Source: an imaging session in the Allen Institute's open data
# Layer 5 cells in visual cortex share only some of their activity with their apical trunks

A layer 5 pyramidal cell has two ends. Its cell body and basal dendrites lie deep in the cortex, where its output spikes begin. A thick apical trunk rises from there towards the surface, where its branches collect input from other cortical areas and the thalamus. Spikes can travel backwards up the trunk, telling distant synapses that the cell has fired. How much of the cell body's activity does the trunk share?

In this mouse, 24 cells in primary visual cortex could be followed from the cell body to a point 100–175 µm up the trunk. Fewer than half of the calcium events in a cell body could be detected in its trunk. Some large events were strong all along this stretch, while others of nearly the same size faded within about 100 µm. Running nearly doubled the number of events in the population, yet an event of a given size left a smaller signal in the trunk. Both the steep loss and the effect of running differ from a published study, and need repeating.

## The cells and the experiment

The mouse was a five-month-old male carrying the calcium indicator GCaMP6f in Rbp4-Cre neurons. This line is known to label both main classes of layer 5 excitatory cell: those projecting within the cortex and striatum, and those projecting to the brainstem. The two cannot be told apart here.

A two-photon microscope imaged eight planes, 25 µm apart, at nominal depths of 150 to 325 µm. Each was 400 µm wide and was sampled 9.5 times a second for 77 minutes. The mouse had no task and was free to run on a disc, which it did for 26% of the time. It watched 55 film clips once each and, in the middle of the session, one 81-second film 20 times in a row. Cell bodies brightened by about 40% over the first half of the session, probably because the focus drifted, so comparisons of running and rest allow for time.

An "event" below is a calcium transient rising at least five times above the noise. Events probably reflect bursts or short trains of spikes, with most single spikes going unseen. The numbers all come from this one session, unless another study is named.

## 1. The upper planes hold the trunks of deeper cells

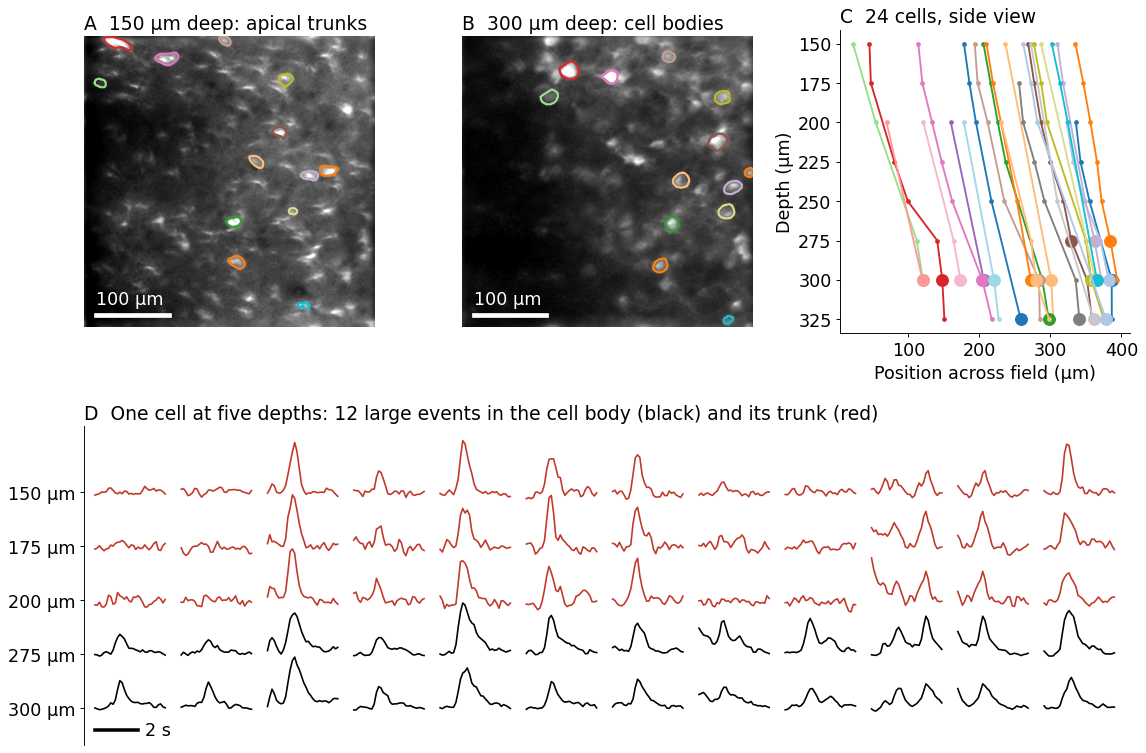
The upper planes contained small bright patches, and round cell bodies became common only from about 275 µm down (panels A and B, where colours mark matching profiles). Of 113 profiles in the upper four planes, 92 shared their activity with a profile at another depth. The matches lined up along nearly parallel paths, as apical trunks should (C); their common slant probably reflects the angle of view. Altogether the 314 profiles belonged to roughly 150 cells. Of these, 108 produced at least 20 events, at a median rate of 1.2 a minute. Between a quarter and a third of them were seen only above the depth of the cell bodies, presumably as trunks.

In the 24 cells followed over at least 100 µm, trunk and cell body had a median correlation of 0.37, against about zero for unrelated profiles. The trunk lay 38–109 µm to one side of its cell body, so light bleeding straight between planes cannot explain the match.

The two compartments handled calcium differently. A trunk event fell to half its peak in about 0.2 seconds and a cell-body event in 0.35 seconds, and the trunk was faster in 22 of the 24 cells. One second after the peak, the cell body still held 20% of its signal and the trunk only a few per cent. The likely reason is geometry: a thin cylinder has more membrane per unit volume through which to pump calcium out.

## 2. Many events fade on the way up

Sharing was lopsided. In the median cell, 76% of trunk events came with a signal in the cell body, but only 45% of cell-body events came with a signal in the trunk. Chance coincidence would give 8% and 3%. The example cell above (D) shows the pattern: its three trunk levels light up together for some events and stay dark together for others.

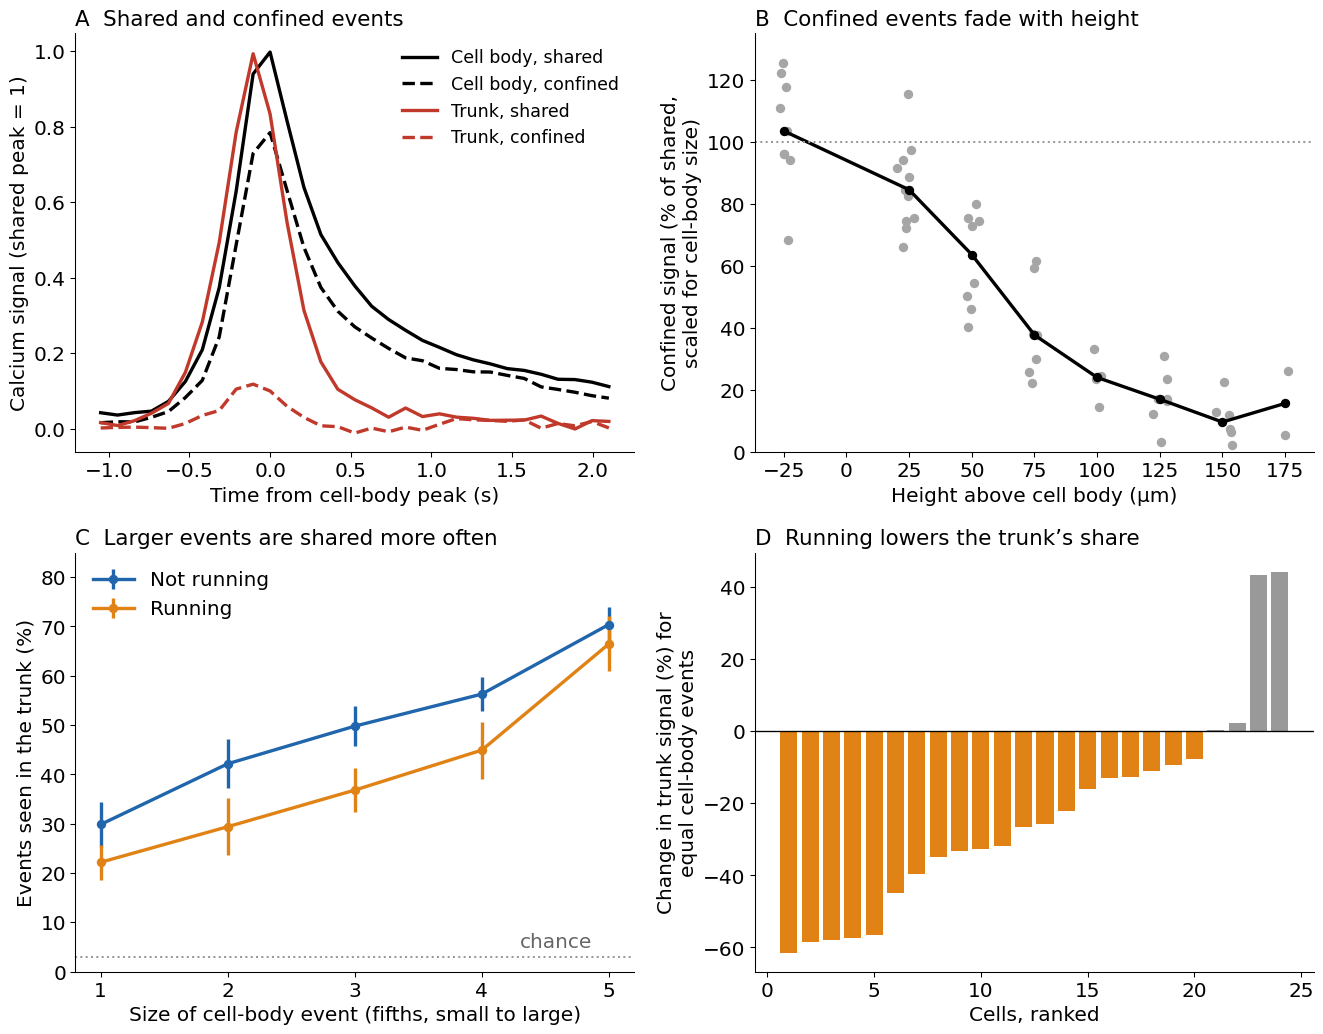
Size mattered. The trunk joined 27% of a cell's smallest fifth of events and 78% of its largest tenth. Part of that trend is simply that small signals are hard to see. But even among the larger half of events, 44% stayed confined to the lower part of the cell. These confined events were 80% as large as shared ones in the cell body, and left only a faint average trace, 9% as large, in the trunk (A). Had the trunk followed in proportion, its signal would have stood about eight times above the noise.

Confined events died away gradually (B). Relative to shared events, and allowing for their size in the cell body, they kept 85% of their strength 25 µm up. They kept 64% at 50 µm, 38% at 75 µm, 24% at 100 µm and 10% at 150 µm. Each of these values rests on 4 to 11 cells. In 16 cells the upper trunk was seen at two levels, and the levels agreed closely on which events were stronger or weaker than the cell body predicted (correlation 0.87). The variation is therefore much more than measurement noise.

A duller explanation is that confined events belong to a second neuron overlapping the cell body. The smooth fading with height argues against this. So does the film: a cell's confined and shared events fell at the same moments of the film about three times as often as chance, whereas events from different cells did so at chance. Some mixing is still likely, particularly where trunks run in bundles. It may also account for many of the trunk events that lacked a partner below, so these are not evidence of independent dendritic spikes.

The pattern of firing may be part of the gate. For a given size, a steeply rising event gave a larger trunk signal in 21 of 24 cells. An event that came within five seconds of another gave a trunk signal about 19% smaller, a trend seen in 17 cells. Together, though, these two features explained only about a tenth of the variation left after size. In slices of mouse visual cortex, layer 5 dendrites fire a calcium spike when the cell body's spikes exceed about 90 per second (Shai and colleagues, 2015). Repeated firing is also known to weaken backward-travelling spikes, plausibly by inactivating sodium channels (reviewed by Antic and colleagues, 2026). A tight burst after a pause may thus fill the trunk, while a looser train fills only the cell body. The cause could also run the other way, with a dendritic calcium spike driving the burst. Calcium cannot show which end led, or whether confined spikes failed or arrived but admitted little calcium.

Francioni, Padamsey and Rochefort (2019) found the same asymmetry in awake mice, but a much gentler one. Events became only 14% rarer between the cell body and the lower trunk, 170 µm above, and about 40% rarer by the far end of the tree. They mainly used the more sensitive GCaMP6s, but found that GCaMP6f understates this loss, so the indicator is not an obvious explanation. Their cells were sparsely labelled and individually traced. Dim trunks and crowded cell bodies may exaggerate the loss here.

## 3. Running reduces the trunk's share

For cell-body events of equal size, the trunk signal was a median 26% smaller when the mouse ran. Twenty of the 24 cells changed in this direction (D above), a result that none of 300 time-shifted copies of the running record matched. The chance of seeing an event in the trunk fell from 51% to 38%. The gap was clearest for middle-sized events, while the largest events usually got through in either state (C).

The reduction was similar in the mouse's two main running periods, which were more than half an hour apart. It was about as large in the raw fluorescence, so it does not come from removing background light. Resting brightness fell by only a few per cent during running, and no more in trunks than in cell bodies, which argues against trunks slipping out of focus. The effect was absent within 25 µm of the cell body.

Three things limit this reading. First, the reduction shrank to as little as 12% among events confirmed in a second plane near the cell body, and to 13–23% when calcium left over from earlier firing was discounted. Active neighbours and the cell body's slow recovery may therefore inflate the larger figure. Second, running and rest mostly fell in different film clips. Third, trunks were still more active overall during running. Late in the session their event rate rose 1.6-fold, compared with 1.9-fold in their cell bodies.

Francioni and colleagues found that locomotion left the coupling between cell body and dendrite unchanged. The disagreement could reflect the indicator, the cells sampled or this particular mouse. If the effect is real, one guess is that running shifts these cells from tight bursts towards steadier firing; cell-body events did rise less steeply during running in 23 of 24 cells. Another is that it recruits inhibition onto the trunk. Whether the change reaches synapses in the uppermost branches, which were not imaged, is unknown.

## 4. A twitch briefly raises activity almost as much as a run

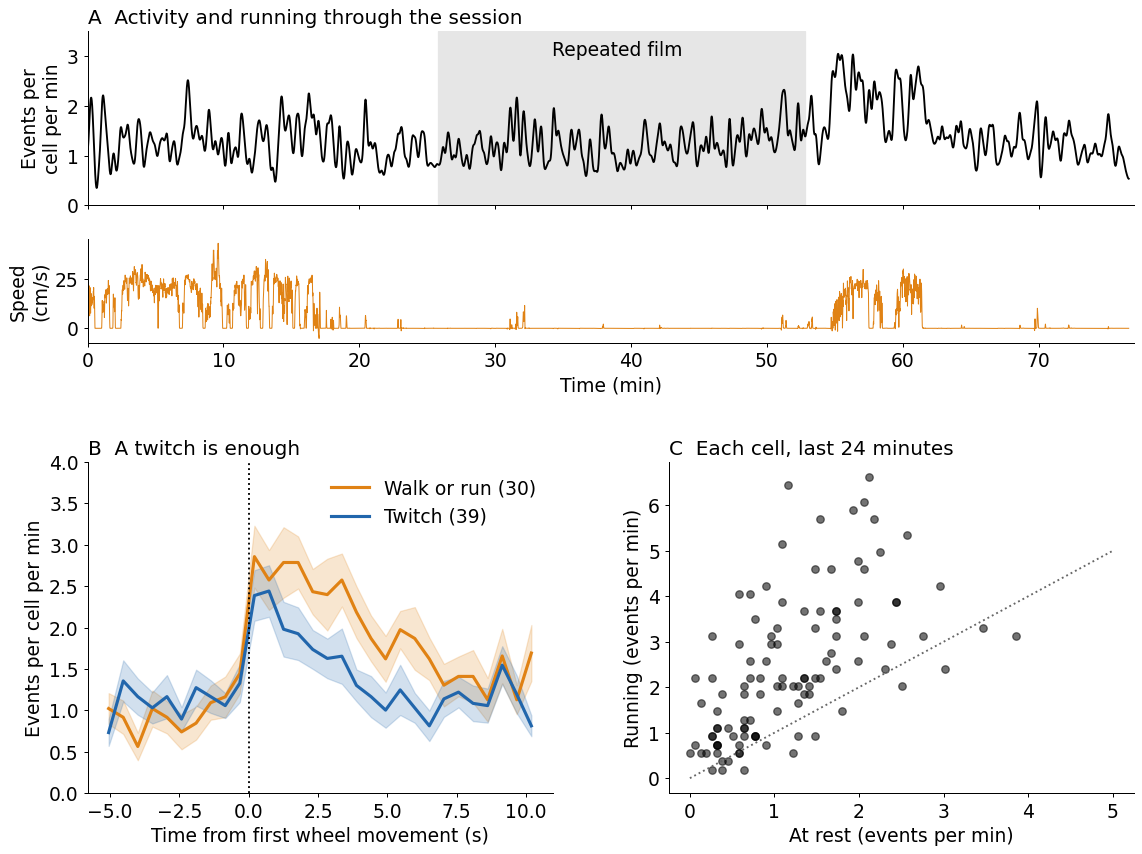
Running raised the population's rate from 0.83 to 1.50 events per cell per minute in the first third of the session, and from 1.18 to 2.43 in the last third. In that later period, about 85% of the cells had more events during running (C). The rise was individually significant in roughly a third, and no cell was significantly less active. Cells that gained most in the first period tended to gain most in the second (rank correlation 0.43). All rates were lower early on, probably because the focus was still drifting, which makes the first running period look unimpressive in panel A.

The cells needed very little movement. On 39 occasions the resting mouse merely twitched, rocking the disc through a median of less than a centimetre. Within the first second the event rate rose from 1.1 to 2.4 per minute, or from about 2% of cells to 4%. It was back near baseline after three to six seconds (B). The 30 real starts of walking or running raised it from 0.8 to 2.7, and for longer. Twitches during the repeated film were scattered across its length, and the rise remained after allowing for the usual response to those scenes.

Faster running added nothing. Late in the session, cells produced 2.9 events a minute at 3–10 cm/s and 2.0 above 20 cm/s. The early period showed the same ordering, although slow speeds also tend to mark the start of a bout.

The cells gave little advance notice. Across all 75 movement onsets, including six of intermediate size, the rate in the preceding second rose only slightly, from 1.0 to 1.2. Before real walks it rose from 0.8 to 1.3. Most of the increase came with the movement or after it, and a change of posture could precede any turn of the disc.

This population seems to register that the animal has become active, much more than how fast it is going. A brief surge of arousal, carried by acetylcholine or noradrenaline, would fit. So would an eye movement that shifts the image on the retina. Pupil and eye measurements were not available to separate the two.

## 5. Cells prefer brief moments of the film, and respond unreliably

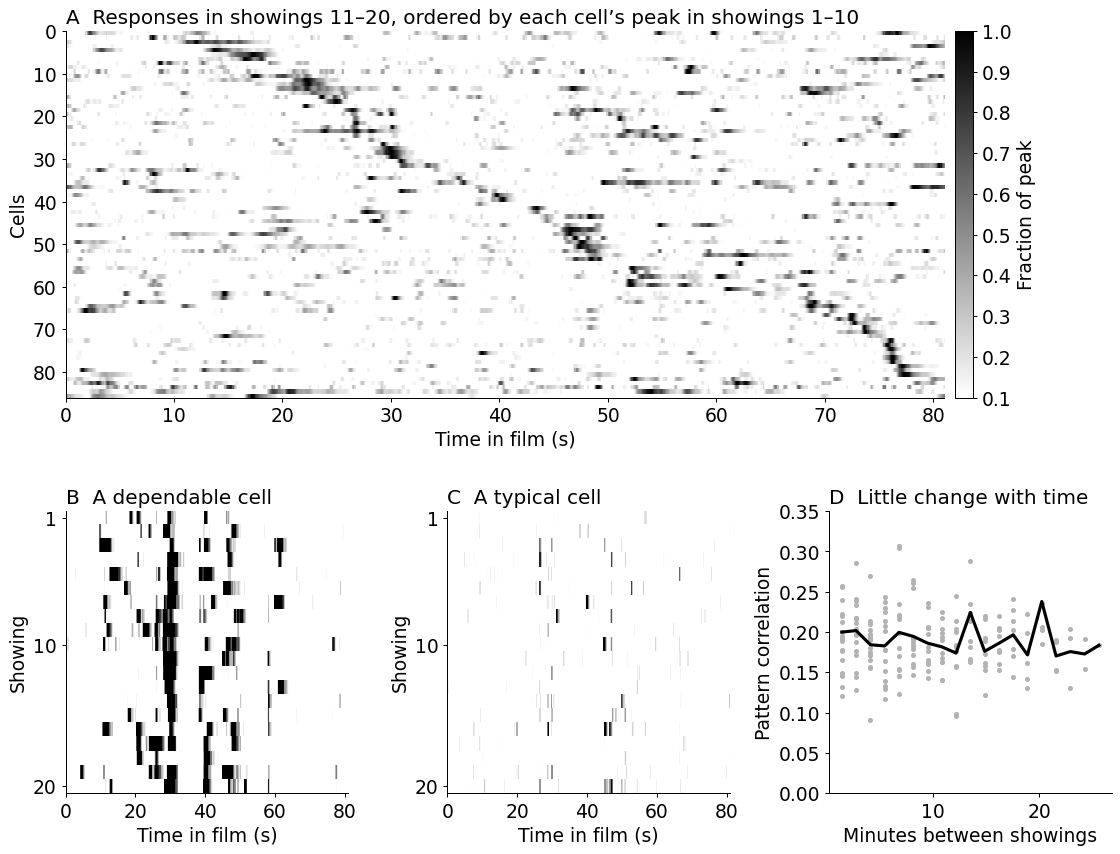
The mouse ran for less than 2% of the repeated film, so these responses describe a resting animal. Of the 108 cells, 86 followed the film more consistently than time-shifted showings would allow. A typical cell's main response lasted about one second, and different cells preferred different moments (A). In any one second, only about 4% of cells were active.

A preference was no guarantee of an event. At its best moment, chosen from the other showings, the median film-driven cell produced an event on 30% of showings, compared with 4% at an arbitrary moment. Only 29 cells did so on at least half of the showings, and five on at least 80% (B and C). A miss need not mean silence: nearly every film-driven cell still brightened faintly, on average, at that moment on showings without an event. The film accounted for about 11% of the moment-to-moment variance in a typical film-driven cell's signal.

Together the cells did much better. Their pattern on a single held-out showing identified the correct second, out of 81, on 49% of attempts, where guessing gives about 1%. Clear transients alone gave 33%. Brief, sparse responses to films are familiar in visual cortex (Xia and colleagues, 2021). They probably arise when a scene briefly matches a cell's receptive field and pushes it over the threshold for a burst.

## 6. Preferences hold for 27 minutes

The misses did not reflect changing preferences. A cell's average response in the first ten showings correlated with that in the last ten at a median of 0.61, as good as the 0.58 between random halves. Population patterns were about as alike when 15–26 minutes apart (0.19) as when one to three minutes apart (0.20; D).

Only 44% of film-driven cells kept the same peak moment, to within a second, from the first half to the second. That might look like drift, but random halves gave 46%. Among the 29 dependable cells, 23 kept their peak.

Nor did the cells tire of the film. Their rate was 1.16 events a minute in the first ten showings and 1.28 in the last ten. Thirteen cells grew steadily more active and very few less. However, cells that gained activity also tended to gain resting brightness (rank correlation about 0.3), so a slow shift in focus may contribute, and the gain is not evidence of learning. The simplest account is a fixed pattern of visual input with a variable chance of turning it into a burst. Changes over weeks, which Xia and colleagues describe, lie beyond this recording.

## 7. Separate cells fluctuate almost independently

Once each neuron is counted only once, little synchrony remains among the clear transients. For cells more than 60 µm apart, departures from the average film response had a mean correlation of 0.014, falling to 0.009 when the mouse was completely still. The strongest shared pattern held 3% of the variance, against 1.4% with the showings shuffled.

There was some structure. The 225 well-separated pairs with similar film responses fluctuated together about five times as strongly as other pairs (0.060 against 0.012), and did so during stillness too. Neighbours within 30 µm reached 0.035, though overlapping light could contribute at that range. Strong partnerships were rare. At rest, 80 of the 108 cells had no distant partner correlated above 0.2, and the remainder formed small groups.

Cells with similar preferences probably share some input, and small shifts of gaze would also affect them together. No large assembly switched on and off as a unit. This near independence helps explain how unreliable cells can jointly identify a scene: one cell's miss says little about whether the others will miss too.

## What this session can and cannot say

The best-supported picture is of sparse, stable, largely independent layer 5 cells, more active with even slight movement, whose trunks strongly register only part of their activity. The further reduction during running is suggestive, and rests on 24 cells in one mouse.

Those cells were recognised because trunk and cell body shared activity, so the most weakly coupled cells would have been missed. Their cell bodies were also shallower than is usual for layer 5. They probably come from its upper edge, and the layer is inferred from the genetic label and their shape. A faint signal that stepped with the film without any delay, almost certainly stray light from the screen, was removed from the traces, and some activity common to all cells may have gone with it. Recording voltage along these trunks would show whether running changes the spikes that the cell sends, or the dendrite that receives them.

